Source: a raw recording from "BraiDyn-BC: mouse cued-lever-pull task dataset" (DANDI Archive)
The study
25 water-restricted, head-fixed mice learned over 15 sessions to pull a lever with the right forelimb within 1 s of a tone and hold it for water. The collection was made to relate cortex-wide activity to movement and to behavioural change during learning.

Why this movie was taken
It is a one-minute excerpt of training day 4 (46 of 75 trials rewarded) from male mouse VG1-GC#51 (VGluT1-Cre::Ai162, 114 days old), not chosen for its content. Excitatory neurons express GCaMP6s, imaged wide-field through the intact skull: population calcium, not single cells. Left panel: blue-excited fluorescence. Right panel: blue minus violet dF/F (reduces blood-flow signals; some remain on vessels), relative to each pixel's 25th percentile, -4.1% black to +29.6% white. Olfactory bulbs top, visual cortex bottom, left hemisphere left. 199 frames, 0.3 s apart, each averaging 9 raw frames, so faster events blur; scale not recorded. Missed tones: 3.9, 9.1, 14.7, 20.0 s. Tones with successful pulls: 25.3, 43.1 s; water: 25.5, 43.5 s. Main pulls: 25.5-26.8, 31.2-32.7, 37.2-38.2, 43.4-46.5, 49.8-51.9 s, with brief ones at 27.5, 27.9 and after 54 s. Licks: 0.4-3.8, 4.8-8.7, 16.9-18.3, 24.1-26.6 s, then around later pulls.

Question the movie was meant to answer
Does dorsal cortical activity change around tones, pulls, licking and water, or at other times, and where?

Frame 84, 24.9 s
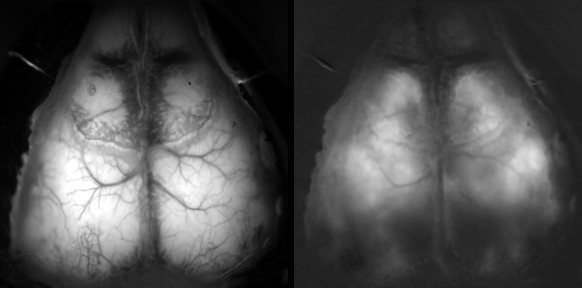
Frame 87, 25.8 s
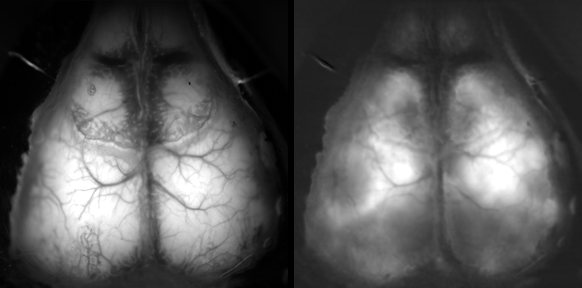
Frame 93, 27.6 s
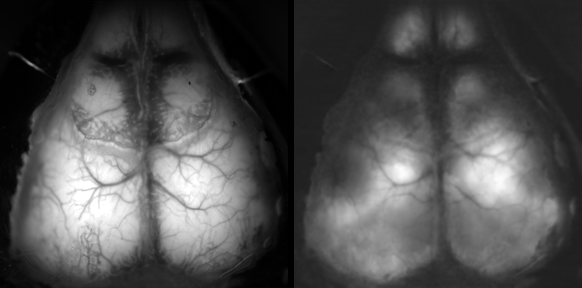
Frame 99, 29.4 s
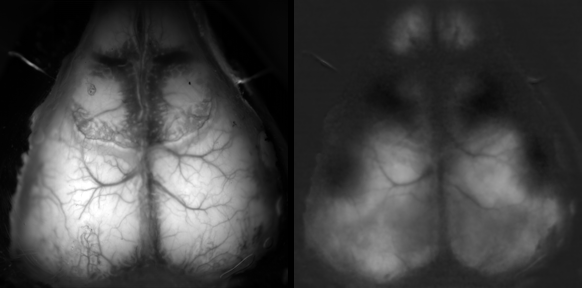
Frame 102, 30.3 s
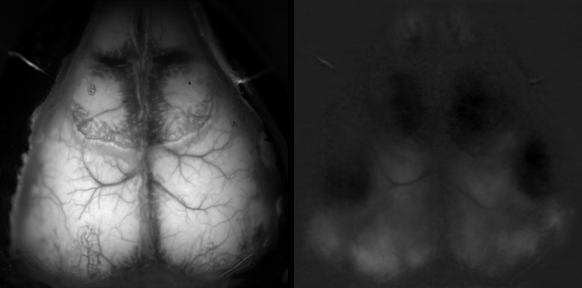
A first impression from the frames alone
Pulls recur about every 6 s with or without a tone, so the second 'successful' trial may be a self-timed pull that the tone happened to meet. Listed pull onsets at 25.5, 31.2, 37.2, 43.4 and 49.8 s are 5.7, 6.0, 6.2 and 6.4 s apart, and a brief pull at 56.3 s follows 6.5 s later. Only the first and fourth follow a tone. The tone at 43.1 s arrived just when the next pull in this series was due, and frontal cortex was already surging at 42.9 s. The pull came only about 0.3 s after the tone. By inference, the cortical rise and pull may reflect an internal timer or a habitual pull-lick cycle after the reward at 25.5 s. Some 'hits' on training day 4 could then be coincidences, which would affect any analysis aligned to successful tones. Extra brief pulls (27.5, 27.9, about 54.1 and 58.1 s) break the regularity, and five or six intervals are few.

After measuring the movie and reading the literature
Some rewarded lever pulls may be lucky coincidences
For about 24 seconds a mouse in early training made five long lever pulls about six seconds apart, only two of them after a tone, but one minute cannot show whether the second rewarded pull answered the tone or only happened to meet it.

What cannot be settled comes first: the decisive test, pull probability after tones against pull hazard matched for time since the last release, needs the whole session, which is not available here.

A mouse on its fourth training day ignored 4 of 4 tones, then began pulling and licking. Five long pulls came about 6 s apart, 2 of them after a tone. The listed times are right, but counting all 10 pulls the interval CV is 0.61, and the even run breaks up into gaps of 4.3 and 2.2 s. Random placement gives so even a chain in about 3% of cases, before allowing for its choice after looking. It repeats uncued in 0 of 4 other task movies, including the same mouse on training day 13, 13 calendar days older.

Cortex does not decide. The frontal step before the second hit is real in six ROIs and in raw blue, but its frame includes or just precedes the 43.1 s tone depending on an unstated label convention. Averaging over 0.3 s could make a tone-locked rise look early. In 4 of 5 such frames a tone-following mouse also stepped up, though its signal is noisier. Uncued frontal onsets, -1.03 to +0.18 s, bracket the second hit's -0.44 s. The first hit has the clear early start: frontal surge and licking more than a second before its tone.

The rule matters most. A pull between trials delays the next tone by 3-4 s, so tone and next pull share a starting point. A blind pull 5.2 s after release would be scored as a hit with chance 0.28-1.0 under observed-type delays, 0 under the literal rule; a tone within the last 0.35 s, as seen, has chance 0-0.17. Tone-blind session simulations gave 17-66% hits; this clip's own gaps gave 65%, against 61% observed, but too many tones (98 against 75), and a 6 s timer gave 207. Against coincidence, 5 of 5 day-4 rewarded pulls came within 0.4 s: chance 0.018, but up to 0.24 if the hold requirement shortens the window.

The paper reports premature pulls, response rates and pulls per minute; I found no coincidence estimate in the passages read. The nearest paper opened, PMC9671502, shows learned pull spacing and slow cortical activity before uncued pulls.

Seen: uncued pulling and the reset rule. Untested: self-pacing as cause, any timer, and how many hits are coincidental. This is ordinary early-training behaviour with a caution for tone-aligned analysis, claimed for these three day-4 clips only.

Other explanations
1) Second hit tone-triggered (about 50%). For: pull 0.3 s after tone; 5 of 5 day-4 rewarded pulls in three mice came 0.0-0.4 s after the tone, chance 0.018 if uniform over 1 s, but 0.056-0.24 if the required hold shortens the usable window to 0.8-0.6 s, and one listed at 0.0 s is too fast to be a response unless rounding or clock offset explains it. In cue-following mouse rec_16131140 (10 of 10 tones answered within 0.3 s) the 5 tone frames with <=0.1 s post-tone signal step by 7.3, 4.0, 8.6, 6.6, 0.4%, so a straddling step does not prove self-timing; that mouse's base rate of steps >=4% is 18% against 4.5% in the main clip, a weak control. Against: 4 of 4 earlier tones ignored; 3 of 5 long pulls uncued.
2) Stable internal timer near 6 s (about 10-15%). For: 4 intervals, CV 0.05. Against: breaks after 51.9 s; 0 of 4 movies repeat it uncued; predicts 207 tones, not 75.
3) Anticipation of the learned tone interval (missed tones 5.2-5.6 s apart; about 25%, overlaps). Untested.
4) Post-reward burst or arousal (about 20%, overlaps). For: no pulls in the first 25 s, then many. Against: first surge and licks precede first tone and reward.
5) Imaging or blood-flow artefact: unlikely (raw blue agrees). Clock or label offset of 0.1-0.2 s: not excluded, and enough to remove the pre-tone start of hit 2. The 0.3 s averaging can smear a post-tone rise into an apparently pre-tone frame; the one-minute excerpt can make a short even run look like a rhythm. Neither produces the listed pulls.

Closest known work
Nearest opened: PMC9671502 (passages). Same: widefield calcium with repeated uncued lever pulls; 4 of 6 mice learned a 3 s lockout with interval peaks there; oscillations 'likely enforced by repetitive and stereotyped recent lever pulls'. Differs: no tone. Left as new: only the suggestion that a tone schedule reset by pulls yields coincidental hits in this dataset, untested.
PMC13738511 / PMC13746218 (abstracts only): phase of a cortex-wide rotational mode at a randomly timed cue predicts whether a mouse pulls. Closest to internal state at tone time deciding a hit; the abstract does not name the dataset or treat hits as self-timed.
PMC12005370 (passages opened): rats; deadline and clock-versus-signal models of premature and cued responses. Same concept, different task, no widefield imaging.
PMC10601372 (passages opened): self-initiated lever pulls with motor-cortex imaging; no tone-coincidence test.
PMC11759285 (search opening only): rats and mice update timed lever pressing; different task.

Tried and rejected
Matched hazard (>=3.3 s after release, or from clip start): main 2 untoned pulls in 20.8 s against 2 in 4.7 toned s, a higher rate after tones and so against coincidence, but the untoned time is mostly the pull-free first 25 s; 799 and 722 have only 0.7 and 0.5 s of untoned matched time. Pre-tone rise as marker of hits: the day-13 missed tone at 57.5 s had steps of +8.3 before and +12.0 in the tone frame with no pull, so it is not specific. The 3.9 s hit in 722 has no pre-tone rise (-0.3 in its tone frame), against the coincidence reading. Change maps and onset leads fail to separate cued from uncued. Onset estimates at 56.3 and 58.1 s are unreliable (earlier pulls contaminate the baseline). The 722 hit with tone and pull both at 41.4 s looks coincidental, but rounding and clock offset prevent a claim. The uncued 37.2 s pull came 4.5 s after release with no tone, which had a 0-0.5 chance under the assumed delays, so the delay model is itself imperfect.

